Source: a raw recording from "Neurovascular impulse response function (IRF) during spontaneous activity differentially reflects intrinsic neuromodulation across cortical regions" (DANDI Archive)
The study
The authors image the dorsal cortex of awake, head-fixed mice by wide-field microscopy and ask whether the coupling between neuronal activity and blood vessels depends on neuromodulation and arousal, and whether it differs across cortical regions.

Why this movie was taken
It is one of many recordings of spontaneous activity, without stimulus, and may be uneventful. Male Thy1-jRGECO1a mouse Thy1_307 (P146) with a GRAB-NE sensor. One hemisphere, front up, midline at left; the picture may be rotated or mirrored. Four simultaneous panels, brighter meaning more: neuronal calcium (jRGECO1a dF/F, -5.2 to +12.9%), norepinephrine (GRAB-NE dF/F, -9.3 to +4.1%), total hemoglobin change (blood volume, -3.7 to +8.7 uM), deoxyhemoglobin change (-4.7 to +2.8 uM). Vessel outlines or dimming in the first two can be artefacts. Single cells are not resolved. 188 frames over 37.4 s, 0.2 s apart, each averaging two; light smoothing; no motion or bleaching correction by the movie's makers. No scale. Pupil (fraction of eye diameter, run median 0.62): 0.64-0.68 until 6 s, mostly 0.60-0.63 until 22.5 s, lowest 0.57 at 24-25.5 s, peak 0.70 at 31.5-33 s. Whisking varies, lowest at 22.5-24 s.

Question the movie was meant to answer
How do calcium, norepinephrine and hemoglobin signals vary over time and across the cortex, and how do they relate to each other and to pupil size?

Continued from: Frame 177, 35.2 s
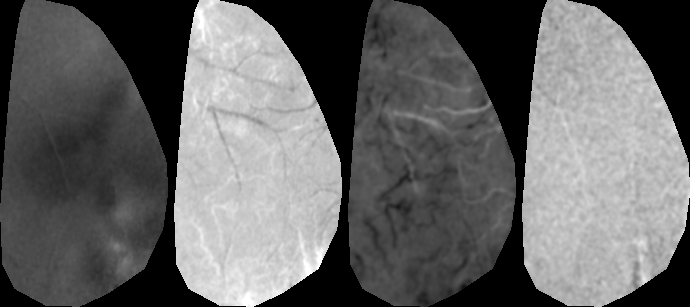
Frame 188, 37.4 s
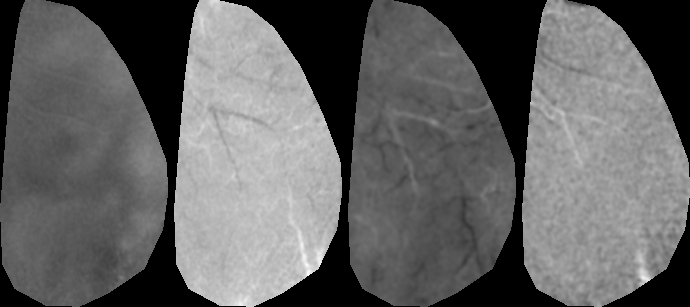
The vessels end their constriction before central neurons wake, so the rebound again looks driven by a vascular or global rhythm, or by conducted dilation. Fine central and posterior branches start regaining blood by about 36.0 s and have mostly blended into tissue by 37.4 s, yet central calcium stays deeply low until 36.6 s. Deoxyhemoglobin is high in veins from 35.4 s until about 36.2 s, then clears as inflow returns. A lateral-posterior vessel, probably a vein, remains blood-poor to the end, although its oxygenation recovers with the rest.

Local coupling may still act laterally: probably barrel cortex fires at 35.6-36.0 s, and a small pale area with a winding branch fills there by 36.6 s. At 37.0 s pyramidal networks ignite together across medial, central and posterior cortex, probably through long-range excitation, but mostly fade by 37.4 s, too late for any vascular answer to be seen.

GRAB-NE dims as blood returns, and its bright posterolateral line matches the emptied vessel, so absorption explains much and any separate norepinephrine change over these two seconds is too small to resolve.

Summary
In this awake cortex, pyramidal networks fire in brief bursts. Arterioles set local blood supply, and deoxyhemoglobin shows whether flow exceeds oxygen use. Central, probably somatosensory, cortex burst repeatedly until about 6 s, strongest at 4.2-5.0 s with posterior cortex, then quietened. Posterior, probably visual, cortex fired at 11.4 s and its branches filled by 12.0-12.4 s. From 9 to 23 s, central vessels emptied and refilled repeatedly, often out of step with local firing. After the pupil's minimum at 24-25.5 s, coupling became clearer: central and then posterior firing at 27-28 s was followed by filling in the same order. Sustained, widespread firing from 29.4 s preceded the largest dilation, which peaked at 32.6 s near the pupil's peak. Deoxyhemoglobin fell and large veins filled, consistent with flow exceeding oxygen use. Constriction followed by 35 s, then a rebound that began before central firing returned at 37.0 s. Adaptation, inhibition, conducted dilation and arousal are plausible mechanisms, none tested here.

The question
The movie answers this partly. Calcium varied fastest. Blood volume followed central calcium by about 1 s (r = 0.7), and in posterior cortex it did so even after the shared hemispheric change was removed (r about 0.56). Yet most regional blood volume change was shared across the hemisphere, and broad constrictions and rebounds often ignored local firing (19.0, 36.0 s). Other work in awake mice also finds a large global hemodynamic component that correlates with the pupil beside a smaller local one [PMC4922613]. Deoxyhemoglobin was the most uniform signal and moved opposite to blood volume about 0.4 s later. GRAB-NE mostly mirrored blood volume (r = -0.87, about -0.85% per uM), as hemoglobin absorption predicts. What remains after allowing for blood was highest at 3-6 s and about 30-31 s and lowest at 24-27 s, following the pupil (r about 0.64 over 1.5 s averages) and calcium. Norepinephrine probably did track arousal, therefore, but slowly and by only about 1%; no constriction could be tied to its release.

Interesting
1. Central vessels emptied at about 9.4, 11.4, 14.2, 15.8, 19.6 and 23.2 s, every 2-4 s. This is as fast as or faster than the 0.05-0.25 Hz usually called vasomotion [PMC12361817], so pulsed sympathetic or noradrenergic constriction, or a movement- or breathing-linked drive, is also possible. I am fairly confident of the recurrence, not of its cause. Longer recordings with breathing, blood pressure and body tracking, plus local adrenergic blockade, could separate these.

2. Medial, lateral and posterolateral calcium patches ignited together at several times (17.6, 29.4 s), yet fired separately or in sequence at others (8.6-9.2, 21.0-21.6 s). They may form one sensorimotor network recruited by movement or a shared thalamic input. Confidence is moderate for the pattern, low for the cause. Sensory mapping, limb and whisker tracking, and thalamic silencing would test it.

3. The part of GRAB-NE that blood volume cannot explain followed the pupil here and in three other recordings from the same dataset, one from this mouse (r 0.81-0.88), where the blood dependence was similar. Confidence is moderate that this is norepinephrine, because calcium and movement rise with the pupil too and the strongest surge at 32-33 s is over-absorbed. Imaging a norepinephrine-insensitive sensor or GFP in the same way, and silencing the locus coeruleus, would test it.

